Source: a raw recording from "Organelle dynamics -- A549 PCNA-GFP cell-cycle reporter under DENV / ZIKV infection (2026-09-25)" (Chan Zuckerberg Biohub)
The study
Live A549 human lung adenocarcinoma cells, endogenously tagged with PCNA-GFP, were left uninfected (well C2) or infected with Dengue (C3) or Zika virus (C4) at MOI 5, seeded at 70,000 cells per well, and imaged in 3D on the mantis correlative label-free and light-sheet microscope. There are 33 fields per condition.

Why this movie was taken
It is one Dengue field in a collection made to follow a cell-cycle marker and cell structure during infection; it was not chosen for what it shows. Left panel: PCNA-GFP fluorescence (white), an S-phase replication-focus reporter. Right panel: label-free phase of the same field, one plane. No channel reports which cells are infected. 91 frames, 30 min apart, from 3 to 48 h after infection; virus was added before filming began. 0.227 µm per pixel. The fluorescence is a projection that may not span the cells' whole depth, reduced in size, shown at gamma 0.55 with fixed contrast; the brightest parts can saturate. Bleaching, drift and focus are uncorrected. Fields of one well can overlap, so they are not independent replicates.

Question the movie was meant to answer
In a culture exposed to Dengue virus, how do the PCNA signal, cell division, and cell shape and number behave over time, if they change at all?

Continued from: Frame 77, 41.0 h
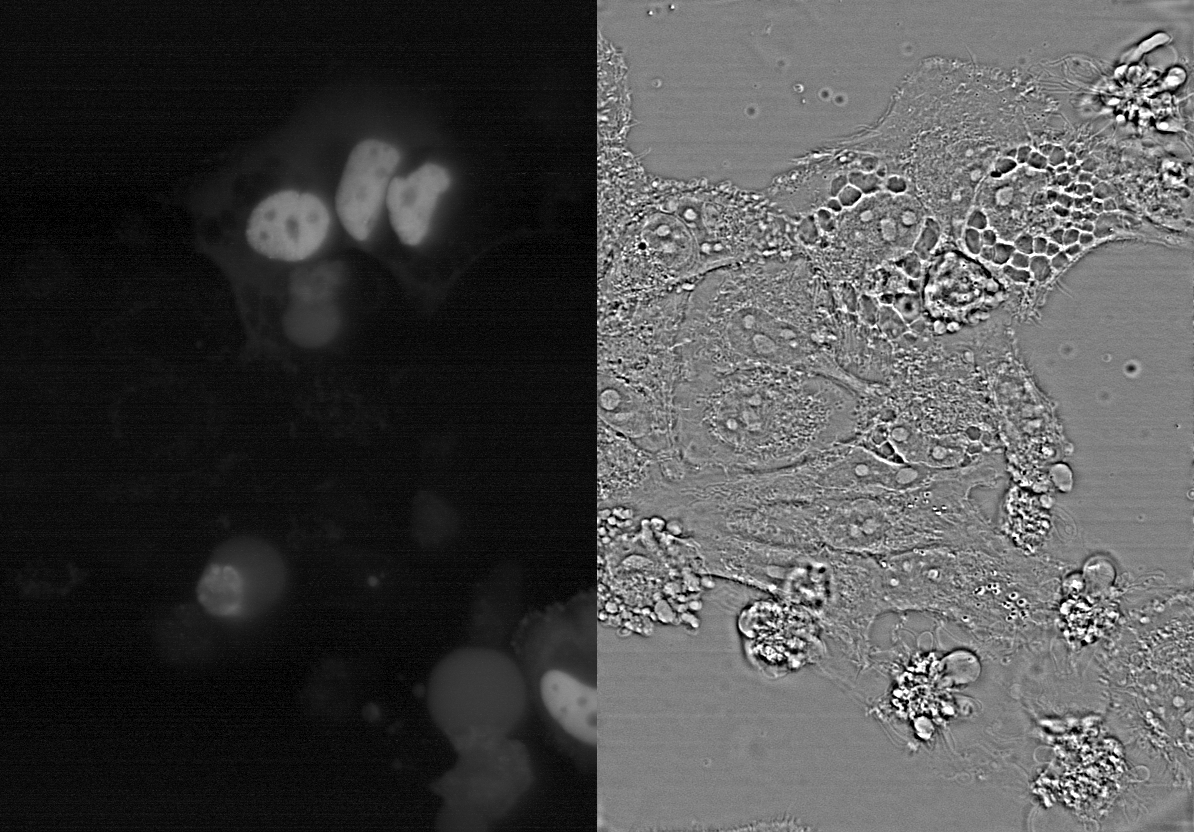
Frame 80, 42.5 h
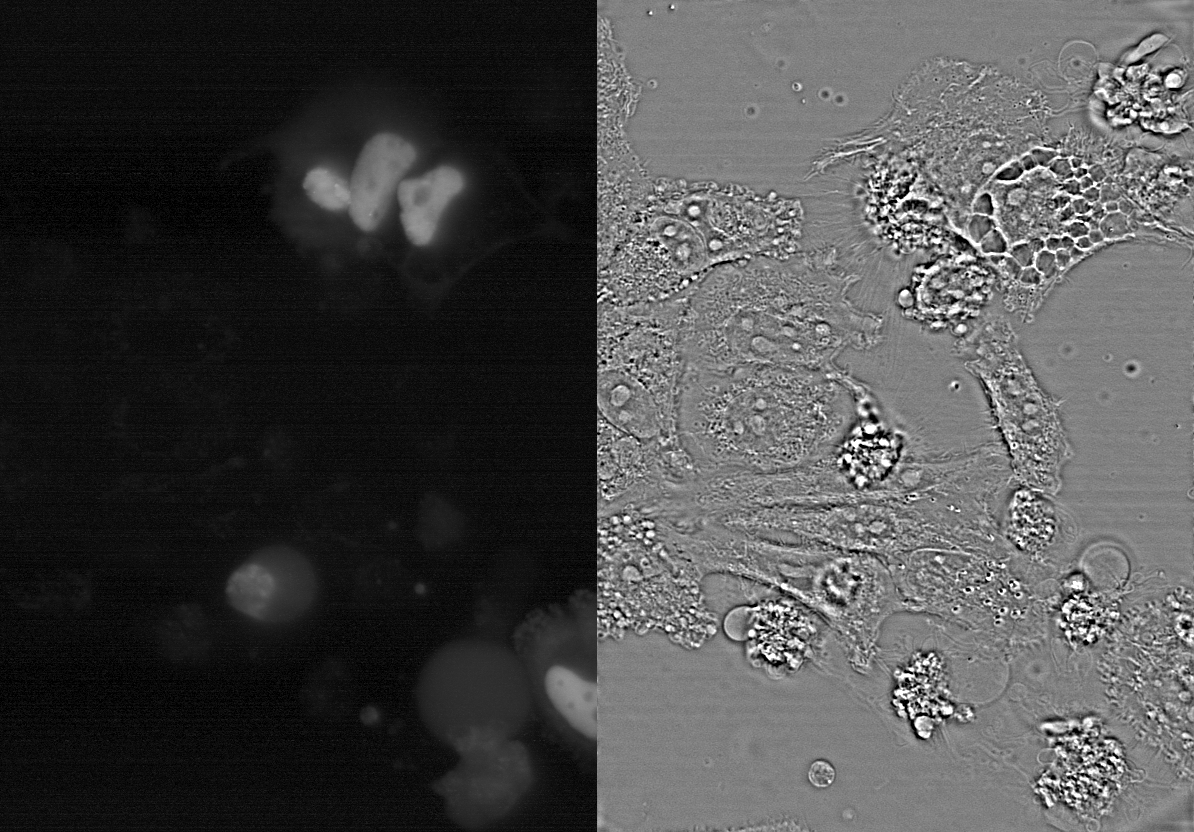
Two heavily vacuolated cells collapse, probably into apoptosis, so vacuolation now looks like a stage that can precede death by hours. The normally shaped central daughter, vacuolated since about 33 h, stays flat until 42.0 h; by 42.5 h it is a blebbing body. Its small, bright nucleus still confines PCNA, which argues against mitosis. It dies about 6 h after finishing S phase, without dividing. An untagged vacuolated cell below it contracts by 41.5 h and condenses by 42.0 h. The foamy right upper cell remains spread, its nucleus even for about 20 h.

The lobed daughter's remnant shrinks rather than bursts: by 41.5 to 42.0 h its dilute balloon has become a smaller, brighter, notched ball. It drops out of view at 42.5 h just as its sister contracts, which fits being dragged away or out of focus better than losing its PCNA. Other corpses extend large, thin balloons, fitting continued water entry.

Not every blebbing cell dies: the elongated right-hand cell loses most blebs and smooths by 42.5 h. Dengue could drive the vacuolation and death, but infection is unmarked.

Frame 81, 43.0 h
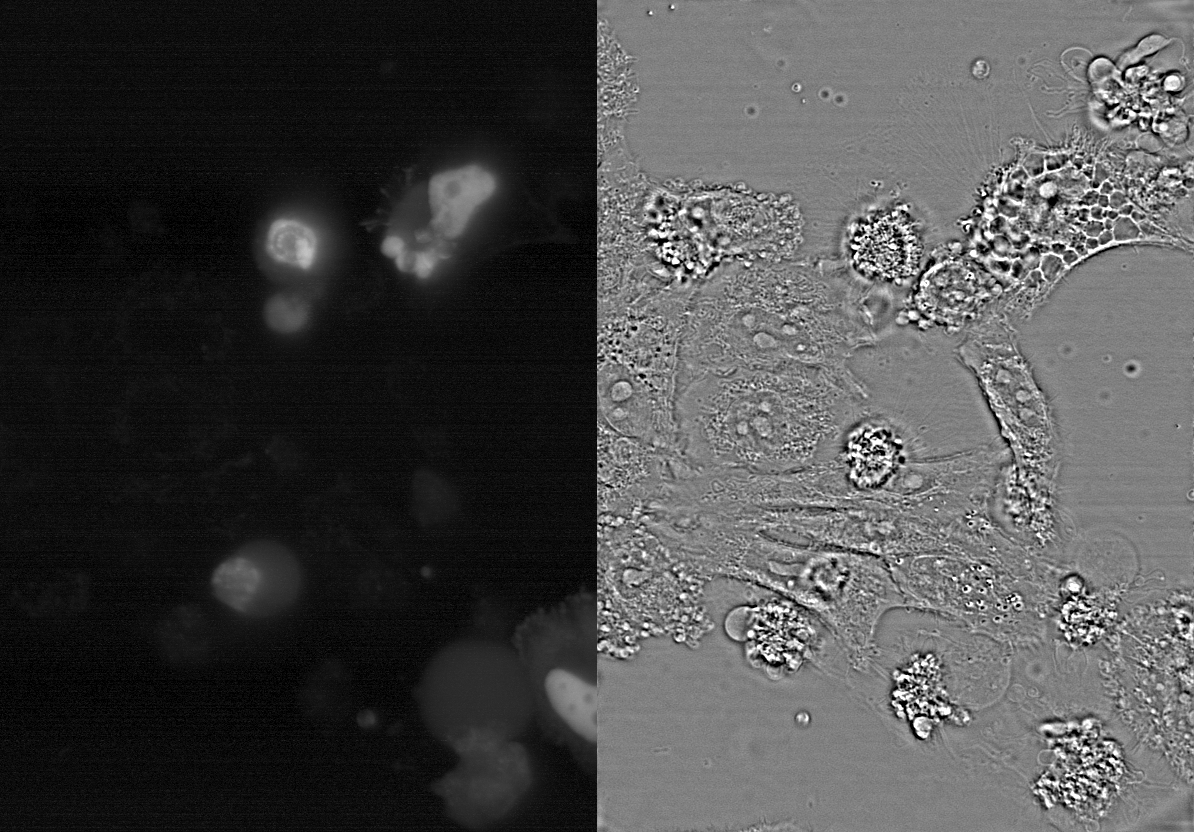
The left upper cell collapses within 30 min, probably into apoptosis, and dies without dividing after about 15.5 h of even, G2-like PCNA. Its broad, flat body has withdrawn, leaving retraction fibres, and is pulled against the foamy neighbour. Its oval nucleus is replaced by a cluster of bright PCNA-filled globules beside a dimmer, PCNA-containing body, fitting nuclear fragmentation with some leakage into the cytoplasm rather than mitosis. The foamy cell's nucleus keeps its shape and nucleolar gap, even for about 20.5 h.

The central daughter's death is now well supported: it has rounded further, and PCNA forms concentric rims with a bright cap, probably reflecting chromatin condensation. The smooth, notched PCNA ball beside it matches its dead sister's remnant of 42.0 h, so that remnant was probably displaced during the contraction, not emptied.

An untagged cell at the upper left also contracts and blebs, while several nearby cells stay flat with clear nucleoli. Death is therefore spreading unevenly; viral cause remains unproven without an infection marker.

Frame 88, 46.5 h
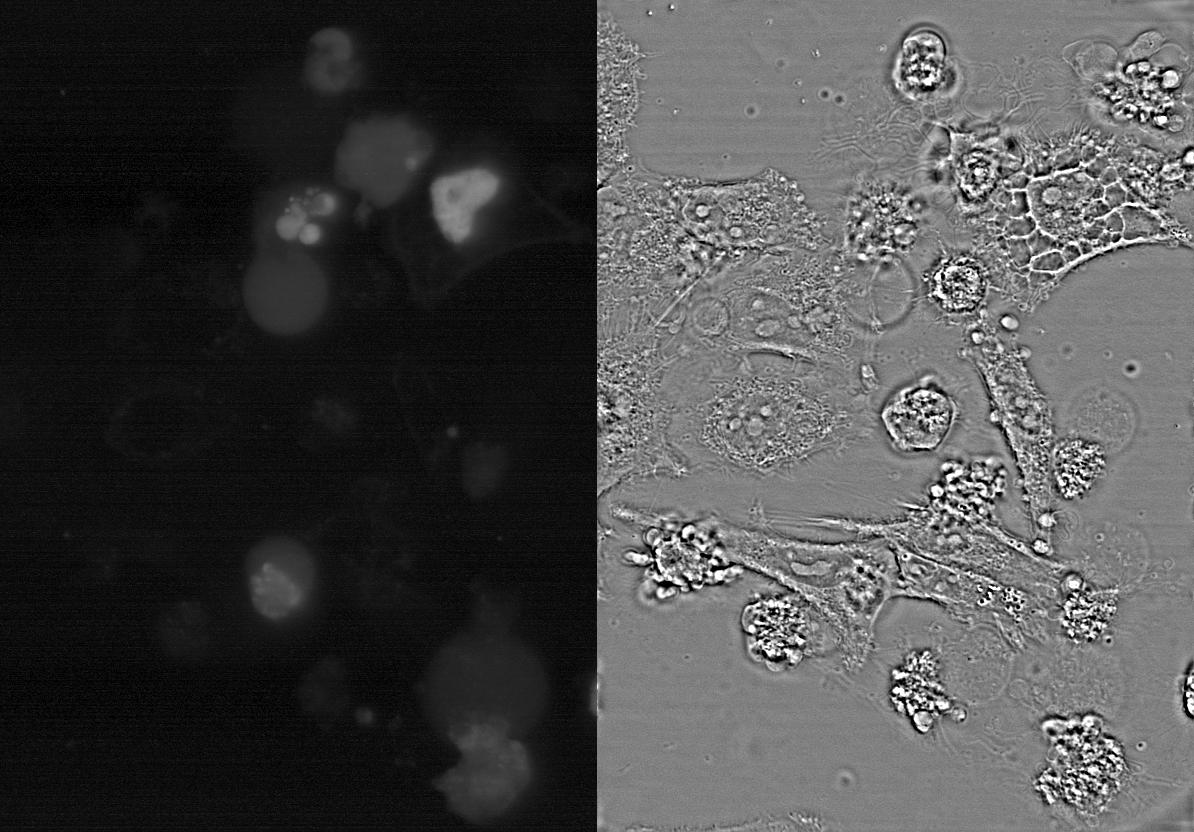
Apoptosis passes into probable secondary necrosis within about 2 h in both newly collapsed tagged cells. The central daughter's PCNA rim sharpens at 43.5 h and condenses by 44.0 h; by 45.0 h its nucleus has broken into globules, and a smooth balloon of dilute PCNA swells through 46.5 h, fitting leakage and water entry. The left upper cell's globules fade as even PCNA fills its body by 44.0 to 45.0 h, so its nuclear barrier fails.

The tagged cell at the lower right margin vanishes between 43.5 and 44.0 h, leaving a rounded body at the edge, probably another collapse. It had kept even PCNA, with no foci, for about 30 h since its division, fitting a long G1 or quiescence; some uninfected daughters stay even as long. Two untagged cells contract into blebbing masses, one by 45.5 h and one between 46.0 and 46.5 h. A weakly PCNA-bearing body, absent at 45.5 h, lies above the left upper remnant from 46.0 h, probably a loose corpse that drifted in. The upper-left cell, however, respreads with clear nucleoli, so its contraction was not death.

The foamy cell survives with larger vacuoles and an intact nucleus, G2-like for about 24 h. No division is visible. Dengue remains a possible, untested cause.

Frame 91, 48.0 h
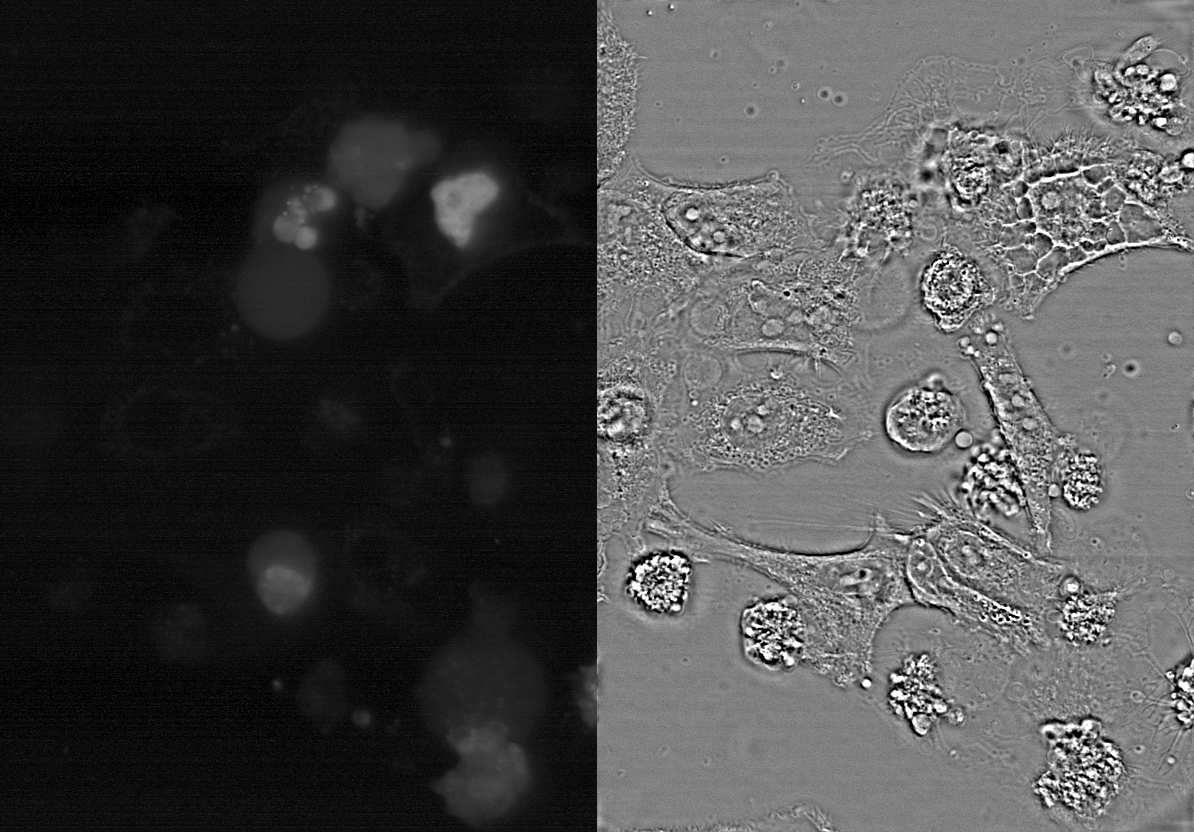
Death continues to outpace recovery. The weakly PCNA-labelled body above the left upper cell's remnant disappears from both channels between 47.0 and 47.5 h, about 1.5 h after it appeared, so it was probably a loose corpse drifting through rather than a cell of this sheet detaching. A very dilute balloon beside that remnant is lost over the same interval. The lower-left untagged cell draws in its blebs and becomes a compact, granular sphere by 47.5 h without forming daughters, favouring apoptosis over mitosis. Another untagged cell, at the left edge, shows a rounded body by 47.5 h; whether it is contracting is unclear.

The central daughter's globules persist beside a balloon still holding dilute PCNA, so its contents have not fully escaped. The foamy cell remains attached, its nucleus even and G2-like for about 25.5 h.

Several untagged cells stay flat with clear nucleoli, including the one that respread. Early division has thus given way to long pre-mitotic delay, vacuolation and uneven death. Uninfected fields in the same experiment are nearly covered by flat cells at 48 h, some still dividing late, so exposure is a plausible cause; only infection staining could tie it to individual cells.

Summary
PCNA clamps DNA polymerases to their template, so its nuclear pattern tracks the cell cycle. Early on, this Dengue-exposed culture cycles: two tagged cells finish S phase, pass through G2 in about 1 to 2 h and divide by 8.5 and 12.0 h. The central daughters re-enter S phase at 14 to 15 h, while untagged cells divide until about 28 h. The later cycle falters. Four tagged nuclei reach even, G2-like PCNA between 22.5 and 36.5 h, after roughly 15 to 24 h or more of replication, and none is seen to divide. One lower daughter shows no S phase in about 30 h. From about 31 h, vacuoles build up around some nuclei. Scattered deaths begin with two daughters (18.5 and 26 h) and spread after 35 h: cells contract and bleb, some nuclei fragment inside, and swelling balloons then hold dilute PCNA, fitting apoptosis followed by secondary necrosis. At 48 h about fourteen rounded or fragmented bodies lie among about ten attached cells, including one heavily vacuolated survivor.

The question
The movie answers partly: it shows the behaviour clearly but not its cause. PCNA cycles through foci and even signal early (3.0, 17.0 and 25.0 h), then is mostly even or in dying bodies (41.0 and 48.0 h). Division is visible from 8.0 h and last around 28 h. Flat, spread cells fill more of the field by 25.0 h, then give way to vacuolated cells, rounded bodies and bare substrate. Three uninfected fields differ: tagged cells still replicate and divide after 40 h in some, G2 lasts about 2 to 4.5 h where followed, and the sheet stays mostly flat with few deaths. Another field of the Dengue well also shows long even PCNA and deaths. This favours exposure over light or medium alone, but wells and single fields are not replicates. Infection is unmarked, and the tagged cells are few and some related.

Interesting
1. *G2-like stalling.* All four later tagged nuclei failed to divide, the survivor for about 25.5 h. This could be checkpoint arrest or mitotic bypass. I am fairly sure of the delay, unsure of the stage. S phase itself was near the uninfected 14 to 15 h in two of the four and longer in two. Cyclin B1, phospho-CDK1, γH2AX and DNA-content staining, in infected and uninfected wells, would separate these.

2. *Vacuolation before collapse.* The central daughter stayed spread for about 9 h after vacuoles appeared, and the foamy cell for over 16 h. Zika induces vacuoles, a signature of paraptosis, in neural progenitors (PMC9555206); here they could be swollen ER or endosomes. Small vacuole clusters also occur in uninfected cells, and one untagged cell here carried some from about 14.5 h yet rounded for a probable mitosis at 25.5 h, so only the packed foam stands out. ER and endosome markers, with viral NS3 or dsRNA staining, would test it.

3. *One faulty daughter per tagged division.* One had several small, weakly importing nuclei or lobes; the other had one lobed nucleus. Both died early; one sister died at 42.5 h and the other probably by 44.0 h. Missegregation is plausible, but two divisions prove little, and in an uninfected field a lobed nucleus finished S phase and divided. Histone-tagged cells, scored in all wells and at lower light dose, would show whether infection raises the rate.

